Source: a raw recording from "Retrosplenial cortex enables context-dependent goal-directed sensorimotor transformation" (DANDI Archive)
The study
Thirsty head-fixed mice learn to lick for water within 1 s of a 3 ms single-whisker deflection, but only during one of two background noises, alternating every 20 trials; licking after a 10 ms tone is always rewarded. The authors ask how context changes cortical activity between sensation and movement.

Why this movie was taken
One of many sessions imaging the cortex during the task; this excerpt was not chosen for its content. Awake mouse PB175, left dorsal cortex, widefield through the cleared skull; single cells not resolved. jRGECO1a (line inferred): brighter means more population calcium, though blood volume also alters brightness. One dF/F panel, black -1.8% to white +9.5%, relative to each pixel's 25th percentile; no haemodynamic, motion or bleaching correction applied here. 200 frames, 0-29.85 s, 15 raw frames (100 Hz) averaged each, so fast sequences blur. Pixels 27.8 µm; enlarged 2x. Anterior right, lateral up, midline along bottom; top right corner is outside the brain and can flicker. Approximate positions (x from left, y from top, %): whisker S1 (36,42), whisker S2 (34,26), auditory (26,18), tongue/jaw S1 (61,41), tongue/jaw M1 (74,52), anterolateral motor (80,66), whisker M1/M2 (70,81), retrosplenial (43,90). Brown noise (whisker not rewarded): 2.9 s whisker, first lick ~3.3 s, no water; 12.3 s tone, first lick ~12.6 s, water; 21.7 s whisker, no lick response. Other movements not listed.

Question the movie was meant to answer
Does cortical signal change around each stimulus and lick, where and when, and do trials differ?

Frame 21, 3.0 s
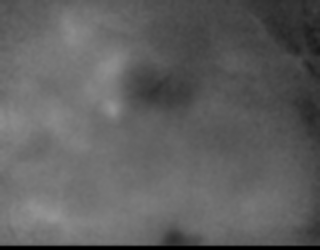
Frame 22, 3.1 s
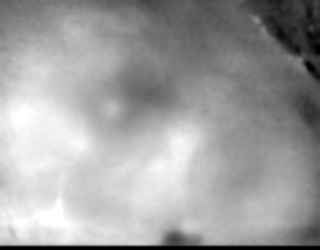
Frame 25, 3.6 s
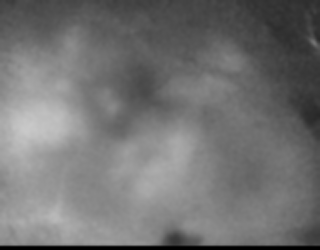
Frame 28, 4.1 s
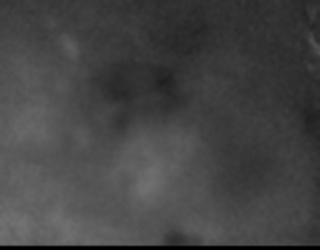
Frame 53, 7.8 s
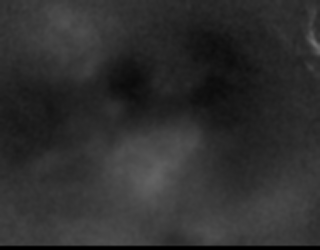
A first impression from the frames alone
A lateral patch stays out of every large activation, then leads in quiet periods. Seen: this patch is a dark hole at 3.0-3.6, 12.8, 17.6, 22.9-23.9 and, during weaker bouts, at 7.7 and 26.4 s. About the same place is part of the brightest arc in quiet periods (19.5, 27.2-28.1, 28.9, faintly 29.9 s), when the limb-trunk core is dark. Inference: a push-pull between an orofacial or lateral network and a body-movement network, by surround inhibition or by switching input. A vessel crosses the patch, so blood could hold it down during bouts, but that would not by itself explain an active arc in quiet periods.

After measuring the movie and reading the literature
Face-area patch joins weakly when limb cortex surges
A patch of mouse touch cortex, possibly serving the snout or front whiskers, brightens less than its neighbours when the presumed limb area surges and can flash on its own at other times, but it was not seen to work in opposition: it also brightened at 15 of 16 strong surges in four mice.

The tests that would settle this cannot be run here: body mapping, face and paw video, haemodynamic correction and the whole session. Names such as 'limb' and 'snout' below are inferred from position.

When the presumed limb cortex surges, a patch in front of the whisker area looks like a dark hole, and in calm moments about the same place is often among the brightest. The first reader saw this correctly. A fixed disc there falls to the bottom tenth of the cortex in several bouts and climbs to the top tenth in quiet frames. The relative deficit beats all time-shifted versions and survives choosing its position in one half of the clip and testing in the other. The disc is not dark throughout every bout, however, and the hole wanders.

The proposed push-pull is not supported. The patch brightens at 15 of 16 strong limb onsets in five movies from four mice, while dropping relative to its surround at 14 of 16. Raw correlation is positive in five of five. In quiet frames of the main movie it is about zero. Negative values come mainly from removing the global mean, which forces them. Evidence the other way: weak onsets are mixed (19 of 29 up; only 2 of 6 in the main movie), though not below shifted times, and partial correlation given an anterior area is negative in three movies.

The deficit repeats firmly in PB173 and PB190, is not significant in PB175 B and is absent in PB185; at the exact same disc only PB190 repeats. Three other movies show frequent focal flashes; overall 43 of 55 come with little limb change. Only 8 of 55 fall in the limb-high quarter of frames, so some gating is possible, but fast activity shrinks significantly in two movies and grows in PB173.

Could processing make this? Per-pixel percentile subtraction cannot make a transient hole, and saturation is slight. Averaging 150 ms hides faster leads or brief inhibition, so zero lag is only that precise. Ring subtraction and scattered light can make a weakly active patch look dark and lift its absolute signal. Thirty seconds gives few bouts. Blood is unlikely as the main cause, since contrast deepens by about 1% within one frame after the stimulus, yet the patch was already low at 2.85 s, and the single tdTomato mouse is a weak control.

The source paper was not found to describe this. The nearest paper, PMC10592480, reports hindpaw activation in locomotion and strong rest activity in lateral areas. What remains is a local example of a known pattern.

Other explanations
(A) Push-pull or surround inhibition (about 8%). For: single strong exceptions (PB185 15.45 s: limb +4.2, patch -3.5), main 26.55 s (-0.9), 10 of 29 weak onsets with the patch not rising, one of them only in PB190. Anterior-seed partial r is negative in PB185 (-0.20), PB190 (-0.43) and slightly in PB175 B (-0.05). Against: 15 of 16 strong onsets rise; weak-onset mean never below shifted times (p 0.15 to 1.0); the anterior seed may be the patch's own partner, so that partial is biased. Falls can be decay of an earlier flash. Inhibition hidden under scattered light is not excluded.
(B) Gating: flashes pause in bouts (about 12%, compatible with the best account). For: PB190, PB175 B. Against: main p=0.19, PB185 p=0.15, PB173 opposite (+0.47).
(C) Blood or vessel as main cause (about 8%). For: vessel-like line, no correction here, patch already low before the stimulus. Against: contrast deepens by about 1% between the 2.85 and 3.0 s frames, faster than blood usually acts (established knowledge); tdTomato slopes equal (0.84, 0.86), no contrast deficit. But tdTomato local contrast does correlate weakly with limb (r -0.20, p=0.04), and it is one mouse with signals near 1% and unknown movement.
(D) Display, baseline or excerpt (about 3%): see full report.

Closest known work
Nearest: PMC10592480 (Shahsavarani et al. 2023, opened). Same: Thy1-jRGECO1a, awake head-fixed mice; locomotion strongly activates hindpaw S1 while anterior lateral frontal cortex shows minimal net activation and loses its strong rest fluctuations; the Discussion names lateral somatosensory cortex among the regions most active at rest; grooming activates mouth and paw areas. Differs: haemodynamic correction and behaviour video, emphasis on frontal cortex, no described test of this patch against the limb core. Left as new: only the local description of this patch (relative deficit with positive absolute coupling).
PMC8285666 (Esmaeili et al. 2021, opened): absolute transient suppression of tongue/jaw cortex after whisker stimulus in delayed-lick hit trials, with spiking; different area and task. PMC10986998 (opened): S1 limb areas are most informative for run versus rest. PMC9974100 (opened): synchronised S1 upper-lip/jaw activity in a pain model. PMC10120783 (abstract only): widefield locomotion connectivity.

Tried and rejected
Global-mean regression: negative, but so are unrelated pairs, including visual-patch -0.69 in tdTomato. Third-area partials: positive in main, PB173 and tdTomato; mixed elsewhere (PB190 visual -0.00, RSC -0.03, anterior -0.43; PB185 anterior -0.20; PB175 B anterior -0.05). Lag: main peaks at zero; PB175 B has a broad low curve with larger r (0.23) where limb leads. Fast activity in bouts: inconsistent. First onset table used a baseline that mixed windows, so signs were recounted over the same 0.3 s. Spectral peak 0.3-0.7 Hz: near the filter edge, not interpreted. My first draft said the deficit repeats clearly in 3 of 4 movies and gave 0.6 mm for 45 px; the held-out test supports 2 of 4, and 45 px is about 1.2 mm if 27.8 µm is one shown pixel. One script failed and was rerun. Literature searches without a closer match: checks.

